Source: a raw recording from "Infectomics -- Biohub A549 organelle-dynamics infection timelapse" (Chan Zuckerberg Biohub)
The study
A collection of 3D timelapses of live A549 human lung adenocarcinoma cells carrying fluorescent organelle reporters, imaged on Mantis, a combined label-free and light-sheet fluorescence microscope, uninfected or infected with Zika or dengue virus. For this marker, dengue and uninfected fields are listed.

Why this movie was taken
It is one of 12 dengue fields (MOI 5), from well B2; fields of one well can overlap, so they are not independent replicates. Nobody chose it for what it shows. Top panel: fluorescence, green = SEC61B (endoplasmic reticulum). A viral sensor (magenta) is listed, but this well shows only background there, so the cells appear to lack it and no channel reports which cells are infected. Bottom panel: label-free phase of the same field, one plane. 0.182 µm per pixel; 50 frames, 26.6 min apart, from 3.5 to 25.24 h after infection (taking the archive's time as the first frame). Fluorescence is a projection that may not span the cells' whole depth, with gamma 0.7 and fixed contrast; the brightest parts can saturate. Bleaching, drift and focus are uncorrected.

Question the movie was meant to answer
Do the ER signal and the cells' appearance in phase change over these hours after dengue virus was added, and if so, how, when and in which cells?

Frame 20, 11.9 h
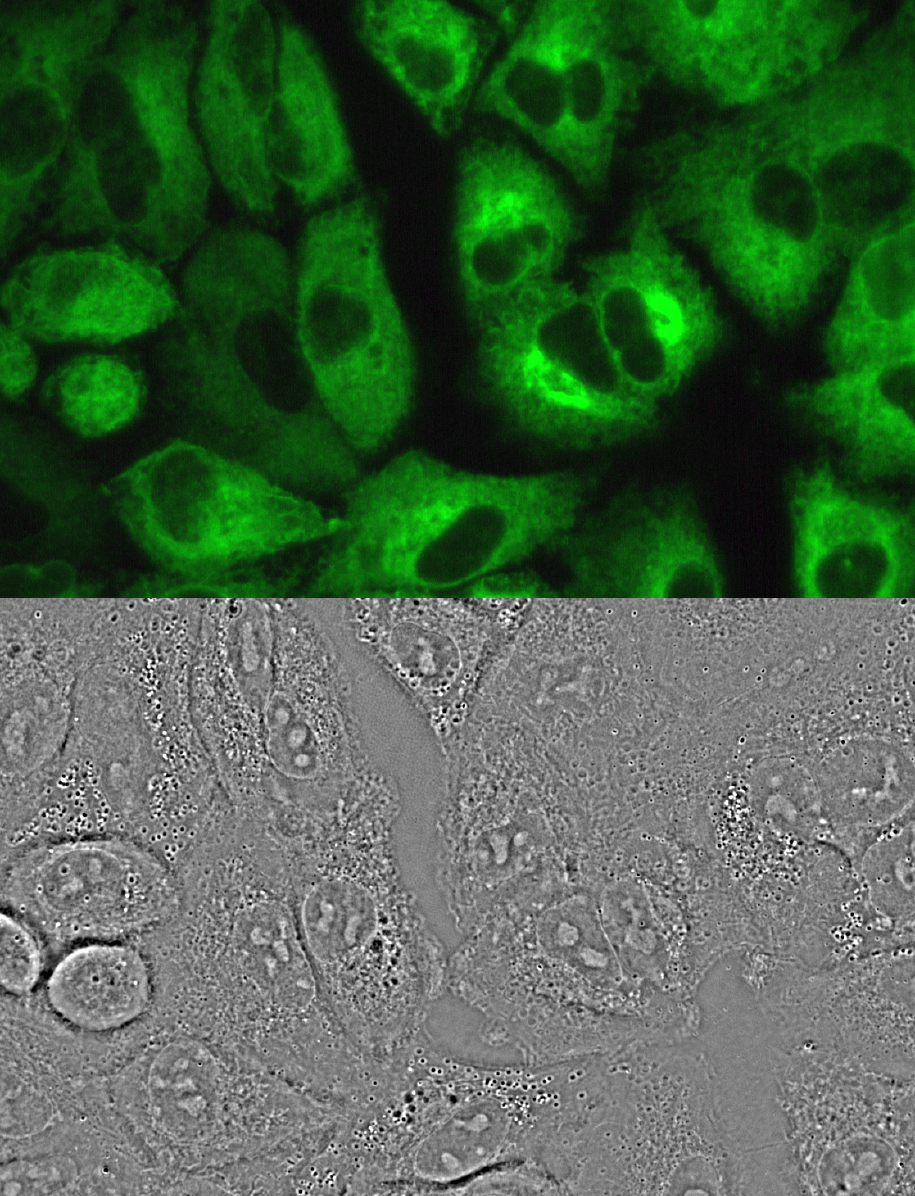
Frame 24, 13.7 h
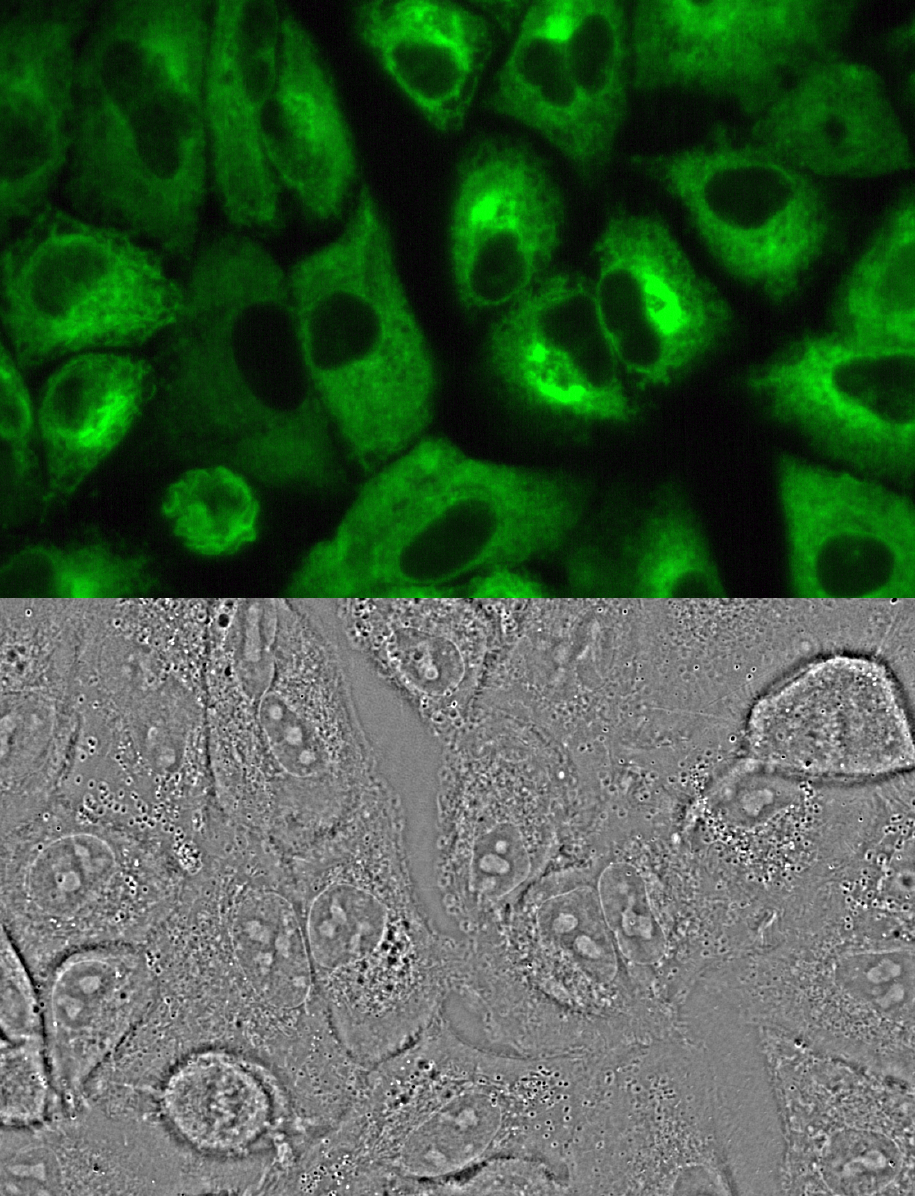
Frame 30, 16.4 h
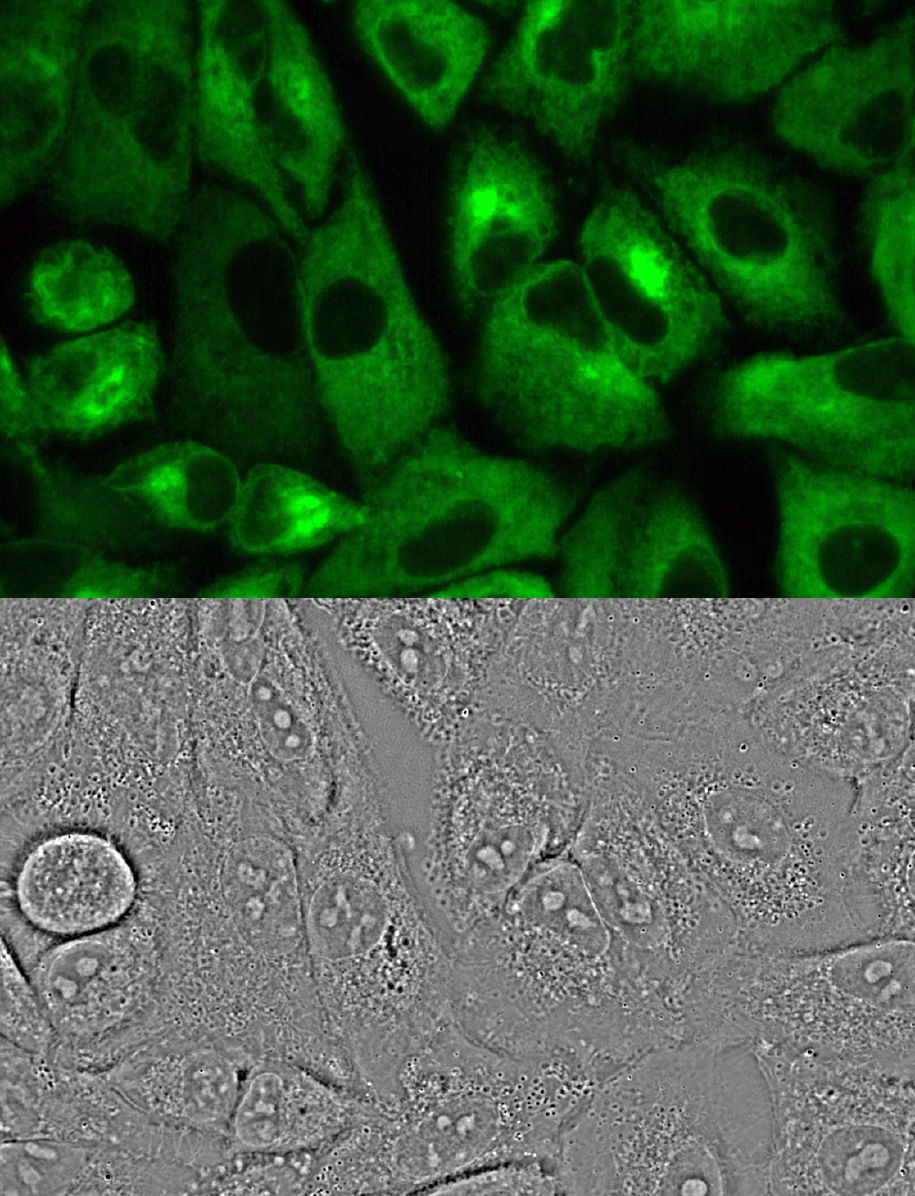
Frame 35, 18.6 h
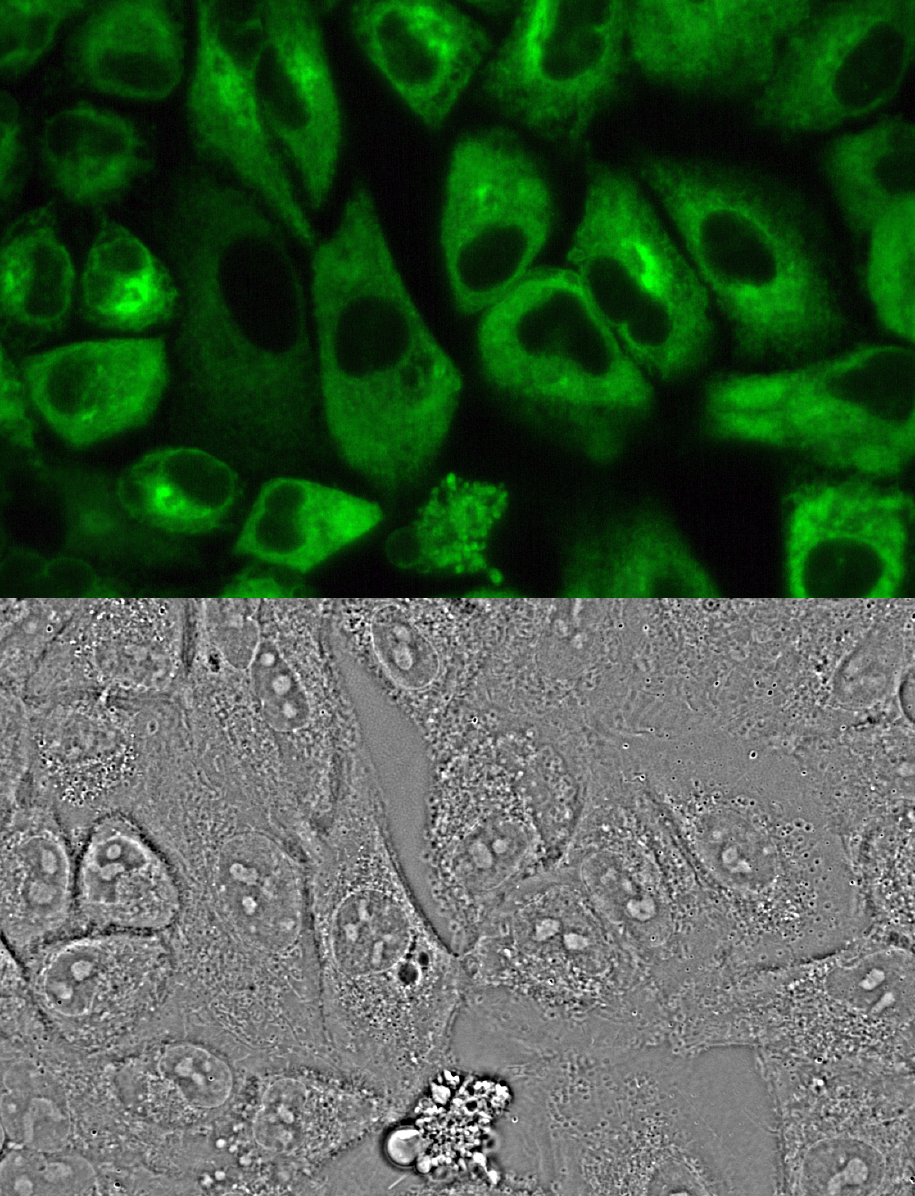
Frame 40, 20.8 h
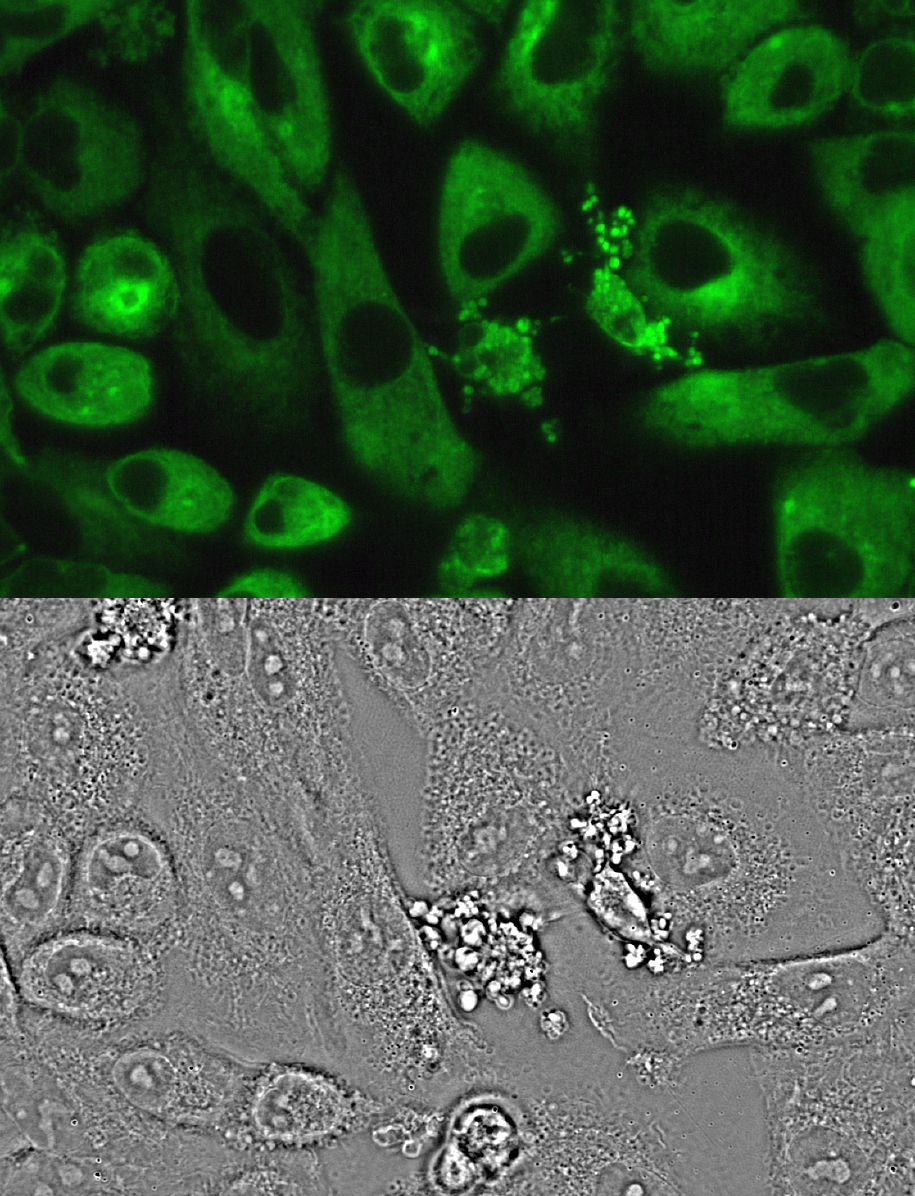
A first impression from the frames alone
One cell repeatedly gathers and disperses its dense juxtanuclear ER, then dies. The frames show a bright SEC61B mass at 14.6 h, diffuse ER at 15.0 h, a mass again at 16.4 h, a crescent along the nucleus at 17.7-18.1 h, thinning at 18.6-19.0 h, a compact mass at 19.5 h and collapse at 19.9 h. The dispersal near 14.6-15.0 h takes one frame interval. In other work, viral ER clusters are reported to grow and merge once formed, so repeated switching is unexpected for a mature replication compartment. Inference: it may be a motor- or height-driven ER state that loses stability before death. The left cell and the cell above switch at other times, so a field-wide focus change does not explain it.

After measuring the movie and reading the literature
Dense ER beside nucleus disperses, sometimes re-forms
In two fields of one dengue-treated well, seven cells were seen to lose a bright mass of endoplasmic reticulum beside the nucleus within about 27 minutes, and two of them built it up again over the next hours.

What could not be tested comes first: there is no z-stack, no infection marker in this well and no sampling faster than 27 min, so depth, infection and mechanism stay open.

One cell of the central pair carries a dense SEC61B-labelled band of ER beside its nucleus, built up gradually from about 9 h. Between 14.6 and 15.0 h it vanishes: the share of signal in the mass falls from 0.48 to 0.06 while the cell's total rises 17%, the mass having been clipped beforehand. Over four frames the share returns to 0.48. A second, partial loss and regain follow, and the cell blebs and dies at 19.9 h. The reader's sequence is correct.

It is not a field-wide artefact: at that interval both neighbours and phase sharpness are steady. The left partner loses its mass three frames later, and its ER signal then fills a lamella already visible in phase. The upper-left cell goes from lacy to uniform in one interval at constant signal and condenses again after over two hours. In all, seven cells in two fields of one well show a loss in about one interval, and two of the seven clearly regain the mass.

The projection could contribute. A change of height confined to one cell might move the mass out of the sampled depth. Totals that do not fall in the three cells measured argue against it, but in the index cell the phase texture beside the nucleus and the signal over the nucleus both rise at the switch. I give this rival about 0.3.

Is it dengue? Juxtanuclear masses make up about 20% of cell measurements in the two B2 fields and about 5% in the two uninfected fields, rising with time only in B2. Against this, the dengue well C4, a sensor-carrying line, has few (0.6% and 7.8%), raw loss rates per clump do not separate conditions, and not all control flags were inspected. The link is inference from one well.

Switching does not generally announce death, since other dispersing cells stay intact for many frames.

The record reports nothing on this. The closest paper I opened, on Zika ER clusters, describes growth, merging and perinuclear convergence, with early clusters disappearing as central ones form. Loss and re-formation of the whole mass is not in the passages I read there or in a dengue ER reporter study. I put a genuinely reversible accumulation of this kind at about one in three.

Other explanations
1. Cell-local change in height or sampled depth (about 0.3). The projection may not span the cell, so a mass could move out of, or blur within, the sampled depth. For: smoother ER and larger footprint when dispersed (R +14%, L +35%); R's phase texture and over-nucleus signal rise at the switch. Against: totals do not fall, neighbours are unchanged, ER newly occupies L's existing lamella. Not excluded; z-stacks are the decisive test.
2. Reporter-driven stacking (OSER-like) that dissolves (about 0.1). Against: B1 cells, apparently the same sensor-less line, include brighter cells without a comparable mass.
3. Mitotic or post-mitotic reorganisation (about 0.1). For: one B2_001001 flag (312,346) was a dividing cell, and two of the small paired cells at the bottom left of main had divided hours before. Against: R, L, upper-left and right-edge cells keep interphase nuclei with nucleoli.
4. Cytoskeletal or calcium transient: a mechanism, untested.
5. Pre-death instability: not general, see above.
6. Segmentation: several automatic flags were neighbour bleed-through, so only eye-checked cells are counted.

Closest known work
Nearest, opened: PMC10754076 (passages, Results 2.2-2.4). Zika ER clusters in HeLa, live at 2 min and 2 h, grow, merge and converge at 0.0413 µm/min into perinuclear main compartments; dengue also has them. Same: gathering of ER beside the nucleus. Left as new: abrupt loss of the whole mass (7 cells) and re-formation (2 cells). It does report that most early clusters disappear while central ones are established, and that division is rare.
Opened: PMC9640912 (passages), dengue in U2OS, 20 min frames, perinuclear ER signal rises over 20 h; no abrupt loss in the passages read.
Not opened, abstracts or openings only: PMC8430881 (dynamic OSER), PMC2668765 (reversible ER fission in neurons), PMC13337110 (ER at centrosomes on mitotic entry), PMC8732269 (ER distribution and tubulin code).

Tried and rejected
Watershed outlines failed for parts of L, U and D (later frames); discarded. The clump detector gave no higher loss rate per clump-frame in dengue than control. The nucleus-based detector flagged losses in 7/474 and 7/595 cell pairs in B2, 0/523 and 2/192 in C4, 2/706 and 3/858 in B1; it found the upper-left and right-edge cells blind but missed R's and L's main losses, and several B2 flags were false. The panel for the remaining control and C4 flags crashed, so those 5 control flags were not all inspected. Overlap of B2_001001 with main was not formally tested. My earlier wording that granules stay unchanged was too broad: it holds approximately for L, not for R.

